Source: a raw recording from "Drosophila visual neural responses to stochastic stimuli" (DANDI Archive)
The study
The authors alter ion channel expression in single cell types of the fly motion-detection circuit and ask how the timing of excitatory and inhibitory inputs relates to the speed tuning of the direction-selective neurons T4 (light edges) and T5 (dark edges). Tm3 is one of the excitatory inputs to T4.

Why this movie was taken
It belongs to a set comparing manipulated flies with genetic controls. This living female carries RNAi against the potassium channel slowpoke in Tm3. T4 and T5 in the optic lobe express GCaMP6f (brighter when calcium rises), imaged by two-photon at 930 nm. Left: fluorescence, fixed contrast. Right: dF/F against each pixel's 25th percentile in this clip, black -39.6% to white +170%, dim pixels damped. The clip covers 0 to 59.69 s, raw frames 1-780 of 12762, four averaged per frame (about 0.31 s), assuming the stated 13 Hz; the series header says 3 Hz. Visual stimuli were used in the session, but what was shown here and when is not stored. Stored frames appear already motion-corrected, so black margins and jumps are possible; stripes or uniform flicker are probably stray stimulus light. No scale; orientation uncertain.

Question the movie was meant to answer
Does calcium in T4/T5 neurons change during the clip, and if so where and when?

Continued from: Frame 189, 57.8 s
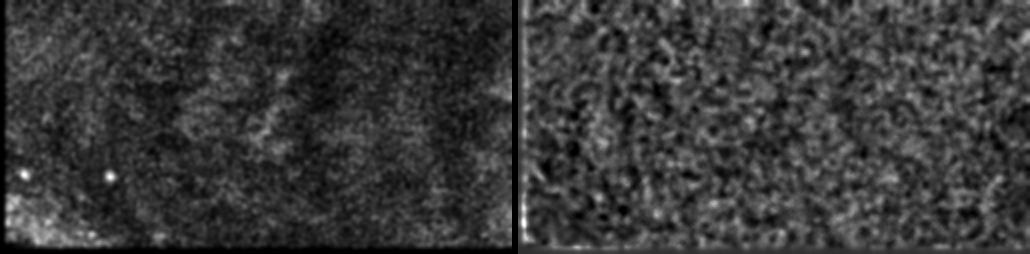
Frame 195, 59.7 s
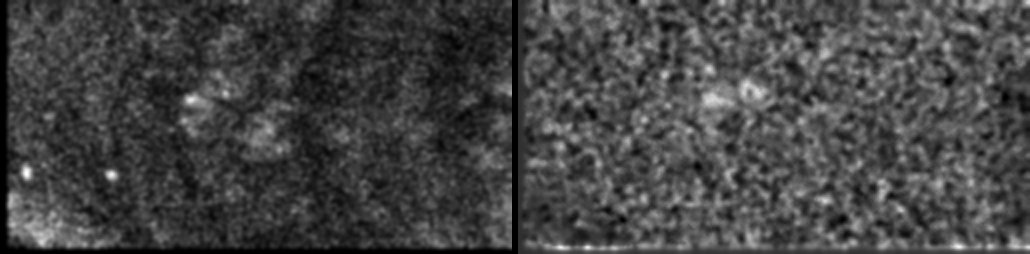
A new calcium wave is crossing T4 and/or T5 arbors as the clip ends, recruiting neighbouring neurites in turn. Local activity begins near the near margin at 58.8 s, becomes a broad patch farther inward at 59.1 s, and two foci lie nearer the central neuropil by 59.4 s. At 59.7 s two distinct patches stand just beyond these, where fluorescence has risen by about four fifths. The lower central strand is also conspicuous in raw fluorescence but not in dF/F, so it is mostly resting label.

The compact spots hardly move, so displacement cannot carry the patch this distance. The front retraces the path of the first wave, over the same sites in the same order, and runs opposite to the wave near 34 s. The stray light is rising evenly again, so a light edge moving much as the first one did probably drives it, with T4 the likelier responder. That the same sites are recruited in the same order supports a stable map of visual space over a chance spread of activity. The clip stops before decay, and no slowpoke effect can be judged.

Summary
T4 and T5 compute the direction of moving light and dark edges. In other work their arbors map visual space, T4 answering brightening and T5 darkening (PMC5582866). Here GCaMP6f shows mostly resting neurons interrupted by short, travelling calcium events, each while the screen's stray light is changing. That light adds equally to bright and dark tissue: it rises at about 7.7 to 13.5, 32.3 to 37.2 and from 56.6 s, and falls at about 19.7 to 25.5 and 44 to 49.5 s. The clearest wave enters at the near margin at 10.5 s and leaves at the far margin by about 12.3 s; each site roughly doubles in fluorescence for one or two frames, a time that includes indicator kinetics. A weaker wave runs the opposite way at 33.2 to 34.8 s. A fainter front, at 45.2 to 47.1 s as the light falls, probably follows it in the same direction. A last wave, from 58.8 s, retraces the first and is still active at the end. Two faint patches at 23.4 s may be a response to the first fall. Under steady light or dark the cells are silent. The brain also shifts repeatedly, most at 16.9 to 17.2 and 36.9 to 37.2 s, probably from body movements.

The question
The movie answers this largely. Calcium does change in T4 and/or T5 neurites. The 10.5 to 12.3 s frames show it best: the patch travels much farther than the compact spots move. The 33.2 to 34.8 and 58.8 to 59.7 s frames show two more waves; 45.2 to 47.1 s probably shows another, and 23.4 s is only suggestive. The slow, even lightening and darkening of dF/F is stray light, not calcium. It suggests light and dark edges swept in turn, and five other flies of the set, two of them controls, respond at similar times. Brightening points to T4 and darkening to T5, but the movie does not identify cell types, store the stimulus or reveal an effect of slowpoke loss in Tm3. That needs stimulus logs and matched measurements across flies.

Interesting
1. Opposite fronts use neighbouring strands. The waves near 11 and 59 s run one way; those near 34 and 46 s run the other way, beside them. Lobula plate layers with different preferred directions could cause this. I am confident of the reversal, not of the layers. Edges in four directions, with layer markers, would test it.

2. Light edges drive this fly more than dark ones. Where the first wave peaks at 11.7 s, fluorescence rises by about 97%; at 23.4 s, when the light falls, it rises by about a third, near the noise. The other flies show dark-edge responses clearly. Weak label or the imaging plane is my guess; the later raw frames and T4- or T5-only labelling would test it.

3. The brain makes brief, partly reversing shifts, as at 36.9 to 37.5 s, with both compact spots moving together. Muscle or visceral movement probably causes them. I am fairly sure of the movement, not its source. Filming the body and imaging a calcium-insensitive red marker would test the source and show whether behaviour changes T4/T5 activity beyond motion artefacts.

